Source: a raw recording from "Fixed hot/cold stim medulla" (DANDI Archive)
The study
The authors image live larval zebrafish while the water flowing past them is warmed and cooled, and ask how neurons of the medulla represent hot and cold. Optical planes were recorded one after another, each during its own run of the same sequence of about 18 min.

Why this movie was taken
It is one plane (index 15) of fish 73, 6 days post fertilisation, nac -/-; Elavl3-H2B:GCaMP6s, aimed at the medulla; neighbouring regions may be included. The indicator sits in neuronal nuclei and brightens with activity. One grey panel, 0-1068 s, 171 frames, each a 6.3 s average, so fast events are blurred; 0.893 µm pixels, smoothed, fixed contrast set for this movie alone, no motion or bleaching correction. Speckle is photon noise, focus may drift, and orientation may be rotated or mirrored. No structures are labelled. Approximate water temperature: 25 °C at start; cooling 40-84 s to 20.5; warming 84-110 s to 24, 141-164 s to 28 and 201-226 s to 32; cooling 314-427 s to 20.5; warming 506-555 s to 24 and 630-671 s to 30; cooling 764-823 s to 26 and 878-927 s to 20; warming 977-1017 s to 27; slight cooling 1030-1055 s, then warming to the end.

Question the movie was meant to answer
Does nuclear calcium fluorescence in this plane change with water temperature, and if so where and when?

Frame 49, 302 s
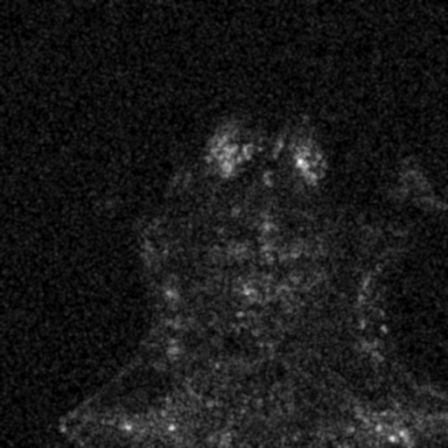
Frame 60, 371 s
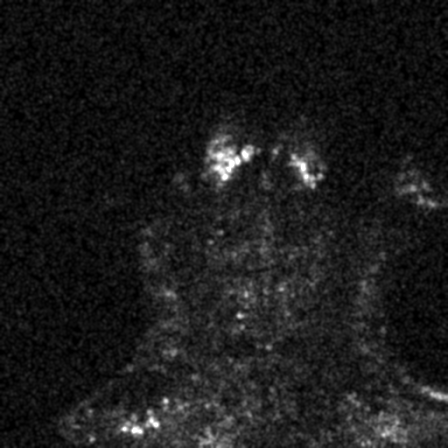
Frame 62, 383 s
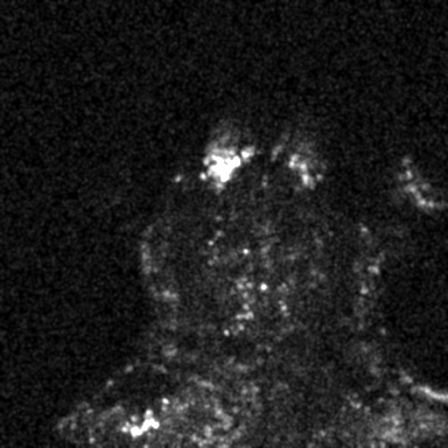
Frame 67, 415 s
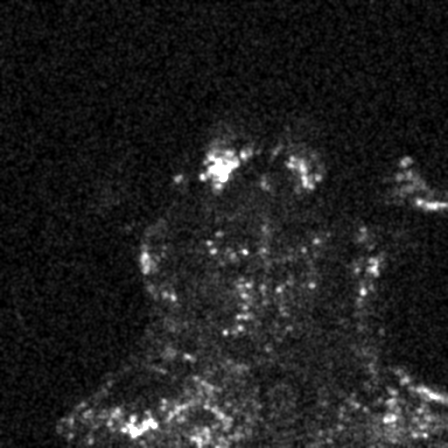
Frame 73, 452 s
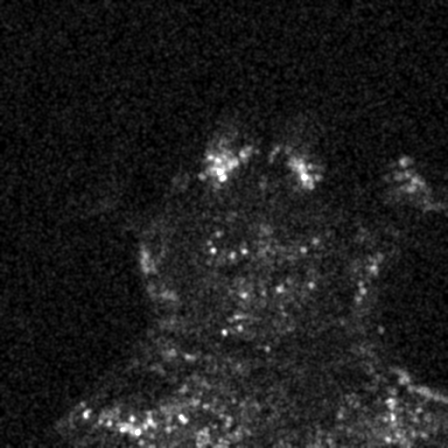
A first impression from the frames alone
Cooling recruits near-midline hindbrain neurons only once the water is cool, so falling temperature seems gated by temperature level. Frames: nuclei brighten bilaterally in three coolings that reach about 25 °C or below (69-75, 383-415, 911-942 s). Cooling from 30 to 26 °C at nearly the same rate (792-823 s) recruits no such set. Most of these nuclei fade during both long cold holds, before warming begins. Inference: the neurons may combine a falling-temperature drive with a cold-level gate and then adapt, which is neither a pure level code nor a pure rate code. Focus moves with temperature, so part of the effect may be the plane entering another depth.

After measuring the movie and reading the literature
Some hindbrain cold cells need cool water, then fade
In one larval zebrafish plane, 17 of 24 hindbrain cells chosen for responding to a first cooling lit up again in two later coolings to about 20 °C but not in one that stayed near 25 °C or above, and most then faded in steady cold; an adapting cold sensor or a combined cold-and-falling-temperature signal could both explain this.

What cannot be settled comes first: without matched cooling steps, a tail record or a depth marker, the mechanism is untested.

The observation holds in this movie. Nuclei on both sides of the hindbrain midline brighten in coolings that reach about 20 °C. Of 24 chosen on the first cooling alone, 24 responded in the second and 20 in the last, but only 3 in the cooling from 30.8 to 25.8 °C and 1 in the slow drift after it. The full pattern appears in 17 of 24. The rates were similar. In the second cold hold 14 of 20 cells lost more than half their response; in the shorter fourth hold only 8 of 21 did, though 13 of 21 lost over 20%.

Image shift follows temperature, so drift is a fair worry. At equal shift the response is about 0.5 during effective cooling and near zero in the warm one, and late in the second hold it fades while shift persists. Neighbours lack the cooling peaks. Averaging and contrast clipping apply to every cooling alike, though averaging could smear brief swim-related events.

Elsewhere the result is softer. The population median repeats in three other planes of this fish and in one other fish; a third fish was unusable. Yet the full pattern holds in only 119 of 318 cells there, and 98 of 318 respond to the warm cooling. The silence is therefore a feature of some cells, strongest in this plane.

The interpretation is partly supported. A mixture of level and change beats both pure codes in 18 of 24 cells here and 241 of 342 overall, while a pure level code is the best of four for 55. Which mixture is open. The reader's product of cooling rate and cold level wins in 17 of 24 cells of this movie. A cold-activated drive that adapts, with no rate input, wins in 205 of 318 cells elsewhere. I lean to adaptation at about 50%, with the gate at 30%.

One feature favours the gate here: near 25 °C, fast cooling beats slow drift in 24 of 24 cells, and onset was warmer after a hot start. In plane 0 of the same fish this holds in only 30 of 104 cells, so it is not general.

The nearest paper I opened, PMC4591370, describes transient then adapted firing in mouse cold endings; PMC10624821 reports mixed rate and cold-level coding in fly brain. What is left is a counted example in larval fish hindbrain. No source paper was found.

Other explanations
1. Falling-temperature drive multiplied by a cold-level gate (the reader's reading), about 30%. For: wins in 17 of 24 cells of this movie; at about 25 °C fast cooling exceeds slow drift in 24 of 24 cells here, 81 of 98 (plane 9), 49 of 85 (plane 1), 21 of 31 (fish 85). Against: only 30 of 104 in plane 0, where the median reverses (0.01 against 0.21); fish 85 medians are both near zero (0.03 against -0.01); loses in 205 of 318 cells elsewhere.

2. Swim, struggle or arousal activity evoked by cold, about 12%. For: a step near 383 s and a dip near 396 s in the main trace; 6.3 s averaging would smear swim bouts. Against: tens-of-seconds responses in a reproducible set of nuclei. No tail record, so not excluded; may coexist.

3. Plane moving in depth with temperature, about 6%. For: shift correlates with response (r=0.83). Against: shift-matched frames differ, responses fade while shift persists, and the population effect repeats in other planes. Shift in the plane is only a proxy for depth.

4. Direct temperature effect on the indicator, about 2%. Against: neighbouring nuclei lack the peaks.

Processing. Averaging, gamma, clipping and lack of motion correction apply equally to all coolings, so they cannot easily create silence in one. Averaging could merge brief events into sustained ones and blur onsets; clipping of bright pixels lowers peaks and would hide fading. Piecewise temperature values and stimulus lag could move onset temperatures by about 1 °C (my estimate).

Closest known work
PMC4591370 (nearest; opened, passages read): mouse cold nerve endings fire transiently on cooling, then adapt to a static level; TRPM8 activation with calcium-dependent desensitisation reproduces both. Same: cold drive plus adaptation gives joint level and rate sensitivity. Differs: mammalian periphery and a model; no fish, no central neurons.

PMC10624821 (opened, passages read): Drosophila central thermosensory neurons range from non-adapting cold thermometers to transient ON cells; TLHONs combine rate responses with higher steady firing below 25 °C. Same: mixed rate and cold-level coding centrally. Differs: fly; transients for heating and cooling alike.

PMC2683941 (opened, passages read): cold activation thresholds of about 25.4 °C in rat and 9.6 °C in frog sensory neurons. Same: thresholded cold activation. Differs: dissociated primary afferents; the passages returned report no fish data.

PMC8456632 (not opened; opening seen): water temperature changes larval zebrafish exploration; behaviour only in the text seen.

Left as new: a count of such responses in larval zebrafish hindbrain nuclei, with silence during a similar-rate cooling from 31 to 26 °C, not found in print in these searches.

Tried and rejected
- Pure rate code and pure level code as the population account: lower held-out fits in every movie. Level remains the best of four for 55 of 342 single cells.
- A drop below a slow temperature baseline without an absolute term: mean held-out R2 0.593.
- My earlier argument that unbounded gate parameters count against a gate: withdrawn after the bounded fits.
- Focus drift as sole cause: disfavoured by shift-matched frames; depth itself untested.
- One fixed level gate for all coolings: onset medians differ by over 3 °C in the main movie.
- History-dependent onset as a general rule: reversed in plane 0.
- The claim that most cells everywhere show the full pattern: false, 119 of 318 outside this movie.
- Fish 90: unusable.

